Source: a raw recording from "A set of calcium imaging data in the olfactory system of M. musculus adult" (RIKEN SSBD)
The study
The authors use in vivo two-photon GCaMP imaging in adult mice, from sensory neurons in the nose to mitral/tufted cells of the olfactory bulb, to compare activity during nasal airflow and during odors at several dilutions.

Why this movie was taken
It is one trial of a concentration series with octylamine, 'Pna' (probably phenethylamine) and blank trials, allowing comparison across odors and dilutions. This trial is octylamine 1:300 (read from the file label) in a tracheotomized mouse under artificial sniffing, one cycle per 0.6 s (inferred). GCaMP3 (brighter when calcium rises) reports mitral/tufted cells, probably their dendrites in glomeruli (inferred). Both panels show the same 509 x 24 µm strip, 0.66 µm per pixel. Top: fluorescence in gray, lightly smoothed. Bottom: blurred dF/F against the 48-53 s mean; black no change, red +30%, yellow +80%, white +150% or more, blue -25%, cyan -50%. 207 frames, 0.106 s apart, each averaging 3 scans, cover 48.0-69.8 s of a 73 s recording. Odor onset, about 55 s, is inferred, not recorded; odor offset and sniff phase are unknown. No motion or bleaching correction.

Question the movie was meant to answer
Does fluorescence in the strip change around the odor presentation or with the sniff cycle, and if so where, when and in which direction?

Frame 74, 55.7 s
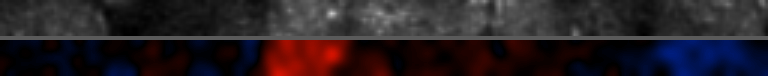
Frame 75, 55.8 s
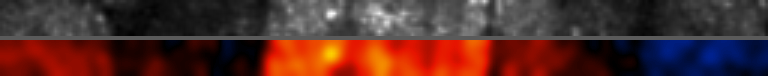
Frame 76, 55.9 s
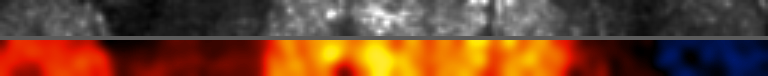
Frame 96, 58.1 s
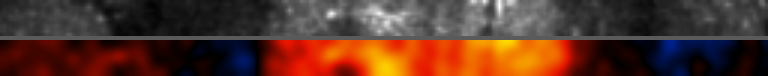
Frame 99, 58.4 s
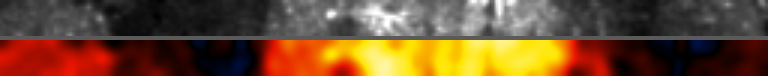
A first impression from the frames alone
Octylamine recruits glomeruli in a fixed order that repeats in every sniff. Calcium rises in the first patch, then the central tufts, then the patch beyond the seam and the left-hand patch, over about 0.1-0.2 s. The order recurs at 58.2-58.4 s, 58.8-59.0 s and 60.1-60.3 s. At 60.0 s and 61.9 s the early patches are rising while the patch beyond the seam is still low. My notes put the lags at about 0.07 s and 0.11-0.12 s, and nearly the same at 1:900 and 1:8100. Latency usually shortens as concentration rises, so lags that survive dilution would be notable as a possible identity code. The left-hand patch fires late across a gap that hardly responds, which argues against a wave simply spreading through tissue. The lags are close to one averaged frame, so their size is uncertain.

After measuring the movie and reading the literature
Smell patches light up in fixed order
In one mouse, patches of the olfactory bulb that respond to octylamine brightened in the same order (first patch, then central, then the patch beyond the seam) in all 30 complete sniffs measured over three trials, a kind of odor timing that is already well documented.

Two tests that the interpretation needs could not be made. Dilution: responses did not shrink over the labelled 27-fold range (beyond-seam peak 2.19, 2.30, 2.44), so lags that survive dilution show little. Identity: the second odor hardly drives these patches, so the same glomeruli cannot be compared between odors.

What is seen is an order. With each artificial sniff of octylamine the first patch brightens, then the central tufts about 67-77 ms later, then the patch beyond the seam at about 132-149 ms. This held in 30 of 30 complete sniffs over three trials in one mouse. The left patch comes before the seam patch in 26 of 30, clearly on the first sniff and almost tied later. In the last burst of the main movie, the left and seam patches do not fire at all, contrary to the first reader's account.

The movie's processing could blur this but not create it. All patches share the same averaged frames, and simulated three-scan averaging returns the true lags, with 25-31 ms scatter per sniff. Two halves of the same patch differ by only about 10 ms. Lags form flat plateaus with steps at patch borders, unlike a scan delay or a wave, and brain movement is negligible. The projection into a strip may merge several glomeruli in one patch.

Some measurements went the other way. At onset in two trials, first and central cross threshold in the same frame. Fitted decay of the first patch is shorter at 1:900 and 1:8100, which could account for 31 and 67 ms of its phase lead there; the fits are weak, the 1:300 trial gives 2 ms, and the first patch also starts rising earlier. The left patch seems to slip 44-55 ms later over a trial, but a fixed-lag simulation slips 35-41 ms, so I drop this as adaptation.

The order is not present in the blank or the Pna trial. The best explanation, about 90%, is glomerulus-specific latency to octylamine locked to inhalation. Its cause, in the nose or in bulb circuits, and its use as a code are untested.

This is known. PMC8059884 reports latency differences between glomeruli that are consistent across repeated inhalations, and PMC12236928 reports that glomeruli keep most of their latency rank across concentrations. The probable source, Iwata et al. 2017, is titled 'Mechanosensory-based phase coding of odor identity'; it was not readable here and its link to these files is inferred. Nothing new in principle is left.

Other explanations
Scan timing: under 3%. Top-bottom halves of every patch differ by a few ms with one sign (-2 to -17), as slow scanning along y would give, while left-right halves show no consistent sign; this supports x as the fast axis. All patches share the same averaged frames.

Travelling wave: about 2%. Plateaus, and the far-left patch fires late across the gap.

Noise or averaging: under 2% for the order, though single-sniff lags are good only to about 10-30 ms.

Different calcium decay: about 5% overall. Rejected for seam and left; not fully excluded for the first-to-central step at 1:900 and 1:8100.

Airflow rhythm mixing: shifts lags by up to about 25 ms; the order survives subtraction.

Motion: under 2%; sniff-frequency shift at most 0.07 display px.

Input latency versus lateral inhibition: cannot be separated.

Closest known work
Nearest opened: PMC8059884 (passages): glutamate imaging on mitral/tufted dendrites; 'Latency differences between glomeruli were apparent in single trials and were consistent across repeated inhalations of odorant'. Same: order repeating each inhalation. Differs: glutamate sensor, awake mice for that sentence, other odorants.

PMC12236928 (opened, passages): glomeruli responding at all concentrations 'largely retained their rank ordering of latencies'; ranks differ by odor. Differs: GCaMP6f, first inhalation, 199 glomeruli, controlled concentrations.

PMC6597857 (opened, passages): artificial inhalation, diverse onset latencies; 0.25 Hz.

PMC5684307 (opened, opening passages): primacy code, earliest units concentration-invariant; spikes.

PMC5902166 (opened, passages): model in which latencies shorten but sequence is kept.

Iwata 2017: not available, not opened.

Left as new: only this odor and these patches in one mouse; no new principle.

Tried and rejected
Left-patch slip as adaptation: came out against; a fixed-lag synthetic reproduces most of it, and central and seam slip too, by 9-23 ms.

Odor-specific phase within one patch: gap at about -82 ms (Pna) versus -36 ms (octylamine 1:8100) on the pre-odor clock; inconclusive because of the 25-40 ms clock drift and possible spill from neighbours.

Scan timing, wave, motion, saturation (0.03% of pixels), noise, nonlinearity, averaging and airflow mixing: rejected as the main cause of the order.

Could not be run: unaveraged scans, sniff pressure, delivered concentration, repeat trials, other mice.

